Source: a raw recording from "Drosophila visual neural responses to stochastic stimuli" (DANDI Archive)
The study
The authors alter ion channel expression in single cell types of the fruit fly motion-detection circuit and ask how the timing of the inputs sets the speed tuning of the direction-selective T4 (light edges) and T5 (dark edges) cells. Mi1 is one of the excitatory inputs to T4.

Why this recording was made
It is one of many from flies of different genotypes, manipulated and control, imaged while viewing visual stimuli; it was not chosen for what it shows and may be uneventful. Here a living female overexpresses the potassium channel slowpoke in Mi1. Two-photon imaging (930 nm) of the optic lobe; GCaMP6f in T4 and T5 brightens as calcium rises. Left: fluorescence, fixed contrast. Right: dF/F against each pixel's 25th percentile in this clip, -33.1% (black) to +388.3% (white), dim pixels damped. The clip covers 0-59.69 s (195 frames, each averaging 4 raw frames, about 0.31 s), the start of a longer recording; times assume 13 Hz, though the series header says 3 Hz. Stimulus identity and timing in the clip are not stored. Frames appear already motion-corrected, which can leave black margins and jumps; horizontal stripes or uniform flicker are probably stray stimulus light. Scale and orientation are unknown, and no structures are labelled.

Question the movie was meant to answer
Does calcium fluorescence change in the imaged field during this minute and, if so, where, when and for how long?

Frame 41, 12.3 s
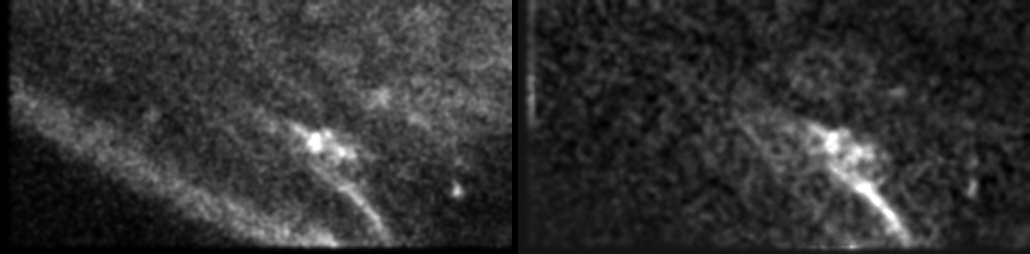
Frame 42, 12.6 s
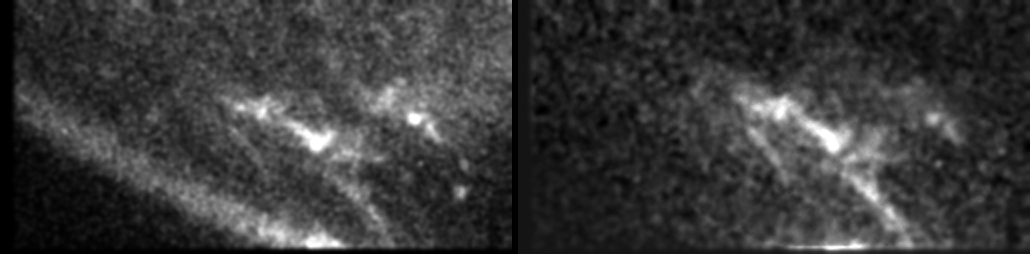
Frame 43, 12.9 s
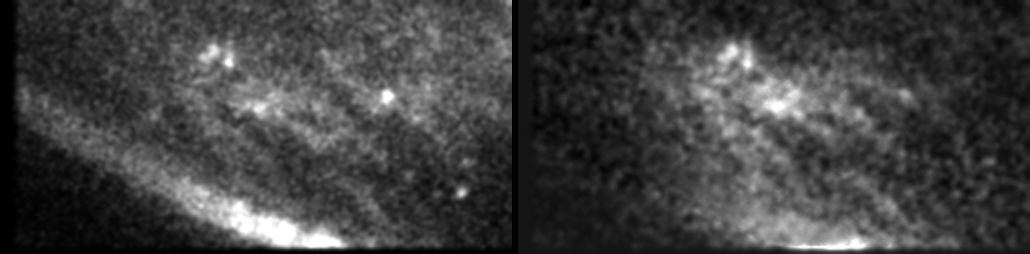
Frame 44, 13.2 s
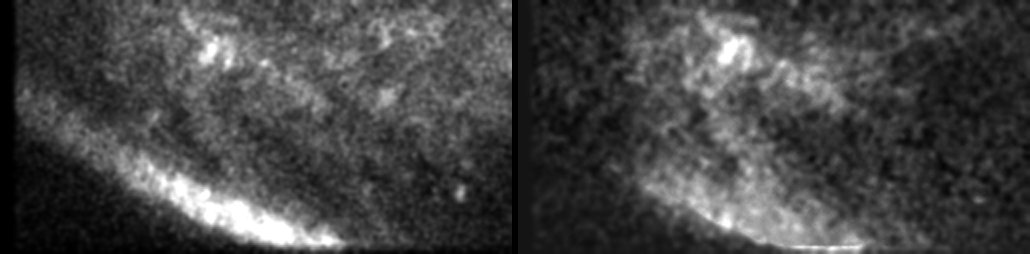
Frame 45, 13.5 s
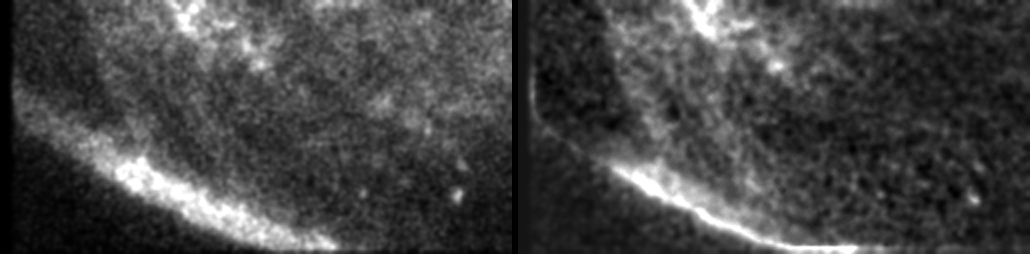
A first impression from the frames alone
Two opposite calcium sweeps share the band but seem to use terminals at different distances from it. Frames: the band peak travels one way at 12.6-14.2 s and the other way at 35.1-36.3 s. When the band peak is at a similar place, the active terminals are not the same: those of the reverse sweep (35.7-36.0 s) mostly lie somewhat farther from the band than the first chain and pair, with partial overlap at 36.3 s. Established: T4 dendrites of all direction subtypes share medulla layer 10, while their axons sort into four lobula plate layers by preferred direction. Inference: one field may show both the shared, non-sorted dendritic map and the direction-sorted output. Oblique axon geometry or a small depth change could also create the offset.

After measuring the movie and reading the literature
Opposite sweeps share a band, differ in terminals
Activity crosses one strip of fly motion-cell tissue first one way and then the other, while partly different endings light up each time; this fits the known sorting of these cells' outputs by direction, although a single minute without a stimulus log cannot prove it.

The claim is only partly borne out in its own movie. At matched band positions, once the frame edge and persistently bright terminals are accounted for, reverse-sweep terminals are farther in 4 of 4 frame pairs, but by only 1-4 px. My earlier 6-15 px was inflated. Terminals also overlap strongly between sweeps (0.76).

Two things do stand. The band is crossed in opposite directions in 2 of 2 sweeps, with similar amplitude. Over each whole sweep, the terminals used at the same place along the band differ: reverse-sweep terminals are farther out in 12 of 14 bins, or 11 of 12 without persistent ones. The direction index changes sign with distance in 3 of 4 stretches, while in bright band pixels it stays near zero. The contrast disappears for the brightest terminals in the tight window, where only 5% are strongly selective.

Other flies give the better test. All six show events near 12, 23.5, 34.5 and 46 s. Direction preference in events one and three agrees with that in two and four beyond a shifted-map null in 5 of 6; the main movie fails. In 4 of 6, events one and two share terminals, as do three and four, more than any cross-pair; the main movie and rec_15983134 fail. The band responds to events one and three only in 4 of 6. Light then dark edges one way, then light and dark the other way, would explain this. No log confirms it, and band and sorted terminals are not cleanly seen together in any of the five other movies.

A small depth change in sweep two (static-spot correlation 0.88 against 0.95) and oblique axons remain possible contributors. Averaging four raw frames blurs moving activity within 0.31 s and can distort matched-frame distances; whole-sweep maximum maps are less exposed, though they favour bright and noisy pixels. Frames were already motion-corrected before deposit. The excerpt holds one presentation of each event, so repeatability within this fly is untested.

The explanation is established biology: T4 dendrites share the innermost medulla layer and axons sort into four layers, T4 prefers ON edges, and GCaMP6f terminal maps with moving edges are published. The source paper could not be opened. Seen: a shared band and partly different terminals. Untested: stimulus direction, polarity, layer identity and any effect of slowpoke.

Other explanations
(1) Slight depth change between sweeps: band place is constant and shifts are at most 3 px, but static-spot correlation falls to 0.88 in sweep 2; not excluded in the main movie. About 7%. (2) Oblique axons and retinotopy: the same place along the band gives a different d and, in 3 of 4 stretches, an index sign change, but the band coordinate need not follow each column's axon. About 6% as sole cause. (3) Response lag, calcium tail and 0.31 s averaging: these affect the matched-frame comparison, which has shrunk to 1-4 px, but not easily the whole-sweep maps. About 3%. (4) Persistent spontaneous terminals: inflated the matched-frame offset; the map offset remains without them. About 2%. (5) Light against dark edges between sweeps 1 and 3: the band answers both, against this. About 2%. (6) Slowpoke in Mi1: stripe pairing appears in 2 flies labelled controls (15982935, 15982470) as well as 2 manipulated (15982427, 15982832), so it does not need the manipulation.

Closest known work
Nearest: PMC8769539 (opened, passages): GCaMP6f in T4/T5 terminals, moving ON and OFF edges, direction maps by layer. Same assay and output map; it images terminals, not dendrites and terminals across opposite sweeps. PMC5582866 (opened, passages): T4 dendrites in the most proximal medulla layer, axons in four layers by preferred direction, per-pixel direction index by layer. PMC7069908 (opened, passages): review of the same map and of T4 ON / T5 OFF preference, citing Maisak et al. 2013, which I did not open. PMC5047565 (opened, passages): terminal maps for cardinal and diagonal motion. Left as new: only seeing band and terminals in one field.

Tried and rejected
Unconstrained registration gave false 15-59 px shifts at frames 42-44; replaced by a bounded search. The +6 to +15 px matched-frame offset did not survive a common window and removal of persistent terminals. Cross-correlation of the main terminal maps gave no offset across the band (dy 0, dx 12) and best-shift searches often hit their limits. ON/OFF pairing failed in main. Peak-time sweep direction in rec_15982832 (same sign in events 1 and 3) contradicts rising-pixel velocity (opposite). Rising-pixel vertical motion in rec_15982427 and 15982935 keeps the same sign in events 1 and 3. Edge-of-frame band indices were unreliable.

